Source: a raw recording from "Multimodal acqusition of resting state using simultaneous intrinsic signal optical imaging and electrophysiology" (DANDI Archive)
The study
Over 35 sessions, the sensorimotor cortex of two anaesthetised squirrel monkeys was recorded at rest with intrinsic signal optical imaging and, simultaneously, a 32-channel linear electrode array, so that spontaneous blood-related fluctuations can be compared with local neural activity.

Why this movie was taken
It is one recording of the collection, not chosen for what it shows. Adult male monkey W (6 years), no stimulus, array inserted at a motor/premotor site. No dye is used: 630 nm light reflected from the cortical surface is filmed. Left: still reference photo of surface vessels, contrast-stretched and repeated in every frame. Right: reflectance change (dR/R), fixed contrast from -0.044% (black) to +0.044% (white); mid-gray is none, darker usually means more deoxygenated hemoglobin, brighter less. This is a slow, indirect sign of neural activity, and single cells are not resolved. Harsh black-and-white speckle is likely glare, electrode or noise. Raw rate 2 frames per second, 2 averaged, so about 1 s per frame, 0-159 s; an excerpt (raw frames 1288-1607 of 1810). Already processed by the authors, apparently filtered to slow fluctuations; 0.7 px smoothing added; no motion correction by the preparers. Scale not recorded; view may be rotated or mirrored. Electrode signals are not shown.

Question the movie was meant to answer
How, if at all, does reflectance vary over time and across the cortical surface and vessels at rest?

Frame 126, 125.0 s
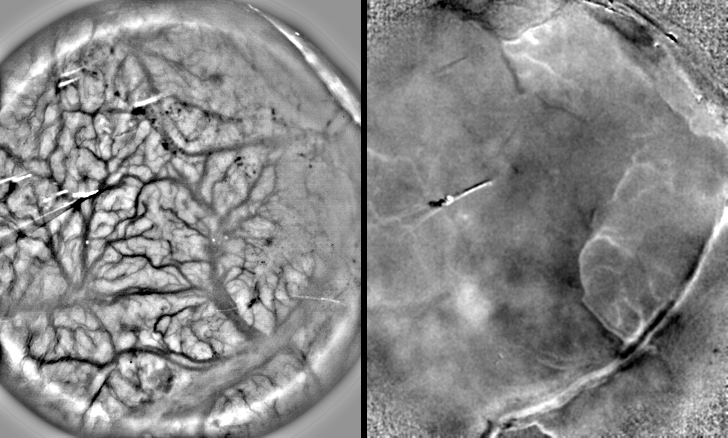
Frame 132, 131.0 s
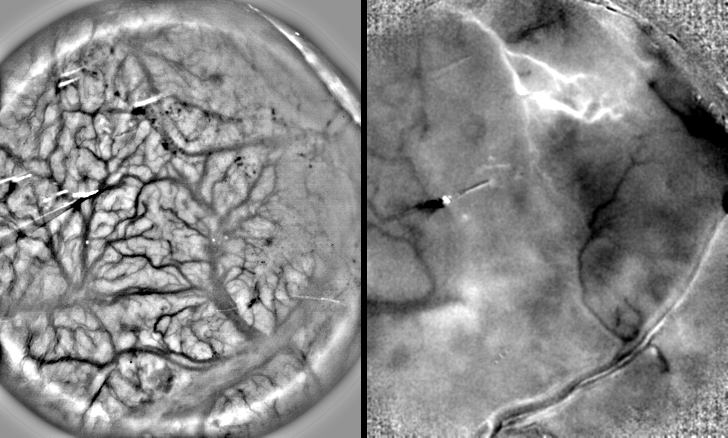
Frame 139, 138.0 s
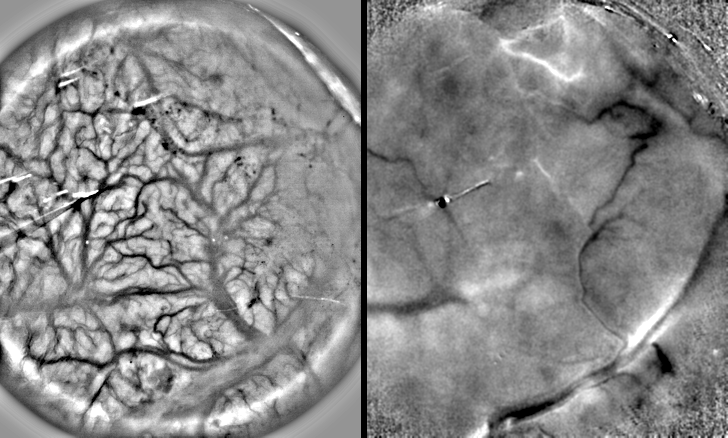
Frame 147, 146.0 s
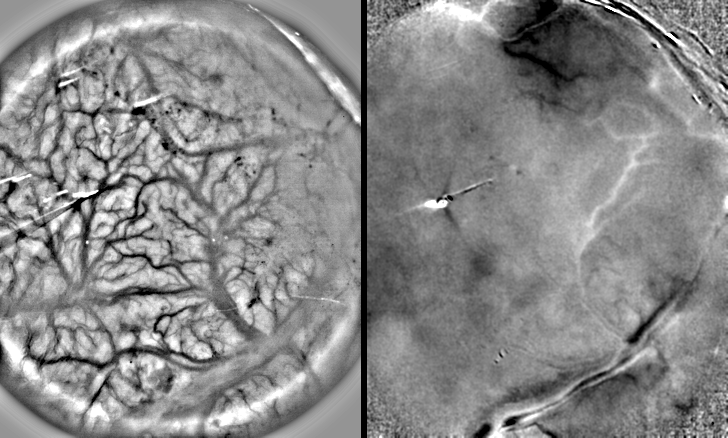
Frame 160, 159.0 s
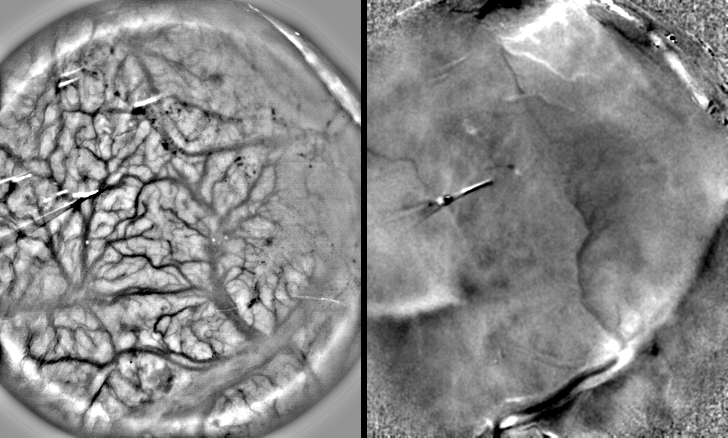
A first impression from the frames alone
A moving divide inside one continuous vessel: its two ends take opposite signals and the switch point shifts. At 131-136 s the stem side is bright while the loop turns dark. At 138-140 s the dark part reaches past the kink toward the stem. At 149 s a bright signal fills the loop and reaches inward toward a dark stem, and by 154 s bright is confined mainly to the kink and loop. At 45-49 s a dark signal similarly entered from the loop and reached the stem. Bidirectional flow in anastomosing pial veins is established as anatomically possible. I infer that this could be a bridging vein with a stagnation point whose position depends on the balance between two territories, so that drainage at rest is switched dynamically. Two abutting but unconnected veins, or a spreading calibre change, could look similar.

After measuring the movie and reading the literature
Opposite slow waves along a looping brain-surface vessel
In one recording of an anaesthetised monkey at rest, a looped brain-surface vessel is mostly bright at one end while dark at the other, and in a few events the boundary slides along it; the vessel is more likely an artery with slow spontaneous waves than a vein whose drainage is switched, but neither artery identity nor flow was measured.

Untested first: nothing here measures flow, diameter, oxygenation or vessel type, so neither a drainage switch nor an artery is proved.

The first reader saw a resting monkey's cortical vessel whose ends carry opposite signals, with a moving boundary. Frames 130-157 show the described sequence. Stem and far limb have opposite sign in 74% of frames and correlate at -0.78. The slide is less general: 3 of 11 opposite-end events contain a clean single-boundary slide of 60 px or more, two inward and one outward, and about a quarter of scored frames have several boundaries.

A moving boundary is also weak evidence of a flow divide. Random-phase fields with the same spatial modes and spectrum reproduce the opposition and most of the movement; only drift per event is marginally larger, p=0.037 uncorrected, and not in the second movie (p=0.11). A switch-sharpness test could not tell synthetic divides from fixed mixtures.

The bridging-vein reading has two further difficulties. In a sharper movie of the same monkey (rec_16217867) the same loop crosses a broad vein, its signal agreeing at r = 0.96-0.98 across it. Raw vein points on one side share that signal, r up to 0.93, which counts against separation; after flank subtraction, all 8 vein sites have contrast of 0.003-0.007 against 0.029 in the vessel. It is therefore not that vein, although it could be another one. Second, a source at the loop is needed besides the two ends in 3 of 4 held-out splits; in the fourth it adds little, 0.87 to 0.90.

I infer slow vasomotion in partly independent segments of a looped pial artery, about 66%. Calibre change is not shown: profile width was equal between phases within 1 px. Standing and propagating versions remain unresolved.

Movement is unlikely to be the cause, since all 9 profiled segments show a single centred peak. Averaging and excerpting cannot create opposite signs, but the authors' filter defines zero, and an unrecorded global subtraction could exaggerate the anti-phase.

The loop repeats clearly in 1 of 5 other movies, where its ends are nearly uncorrelated (0.11). Anti-phase is thus a property of this excerpt, from one loop in one animal.

The record does not mention it and no source paper was found. The nearest paper opened shows slow waves through surface arteries of anaesthetised rats. What is left as new is a single primate loop with opposed ends; laser speckle or line-scan flow with arterial identification would test it.

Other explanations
1. Arterial anastomosis whose flow watershed really shifts: about 12%. Fits the loop; needs flow data.
2. Bridging vein with moving stagnation point (first reader): about 7%. For: continuous path, opposite ends, sliding crossing in 3 of 11 events. Against: crosses the broad vein with little shared local contrast; a loop source is needed in 3 of 4 splits; the null gives most of the same crossing behaviour. Sharing no signal with one vein does not by itself exclude another vein.
3. A narrow vein with local blood-volume or oxygenation swings, without a moving divide: about 9%.
4. Tissue signal behind the vessel: about 3%. For: vessel-flank r 0.85, flanks at the loop reach three quarters of the vessel value. Against: sharply profiled peak in all 5 main segments.
5. Motion, focus, splice or display artefact: about 3%. All 5 main segments and 4 other5 segments show one peak centred on the vessel, not paired edges; frame differences are smooth.
Within the best reading, standing independent modes against propagation is unresolved: the null fits most statistics in main, while other5 has more local phase difference than null (0.191 against 0.157, 0 of 300 surrogates); overall phase direction is not different from zero.
Processing: 2-frame averaging, 0.7 px smoothing and excerpting cannot create opposite signs at separate places. The authors' temporal filter sets zero and the slow rhythm, so sign is relative; any global-signal subtraction by them could add to the negative correlation and cannot be checked. The excerpt (160 s) may overstate the anti-phase.

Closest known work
Nearest opened: PMC12715225 (passages read): anaesthetised rat, slow vasomotion near 0.1 Hz as a travelling wave through surface arteries, driven by the arterial tree, 4.1 mm/s in the slow-wave animal, proximal leading. Same: slow waves along surface vessels under anaesthesia. Differs: rat, identified artery, consistent direction, higher frequency; no anti-phase loop in the passages read.
PMC12361817 (passages read): awake mouse laser speckle; its introduction, citing others, says waves travel along single arterioles and neighbours can propagate in opposite directions.
PMC6099526 (passages read): human cortex; phase differences up to nearly one period within a region; arteries do or just do not take part.
PMC12159494 (passages read): rat ultrasound, travelling vasomotor waves, increased after inflammation.
PMC10519592 (opened, keywords found no passage): model of collateral arterial supply.
PMC11257831 and PMC10581232: not in the open collection; leads only.
Left as new: one primate looped vessel with its two sides in anti-phase in one excerpt.

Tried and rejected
Switch-width and low-rank tests: synthetic moving divides and fixed mixtures overlapped, so not used. Whole-record lags: mostly 0, never a consistent direction in main. Two-end prediction with lags overfitted. First loop-source test (R2 0.52 to 0.87 and 0.48 to 0.91) scored its own predictor pixels; replaced by a check. My earlier claim that the broad vein shares none of the signal was too strong: raw points right of the crossing do, and only the flank-subtracted contrast does not. Profile width, dark against bright: no difference beyond 1 px.

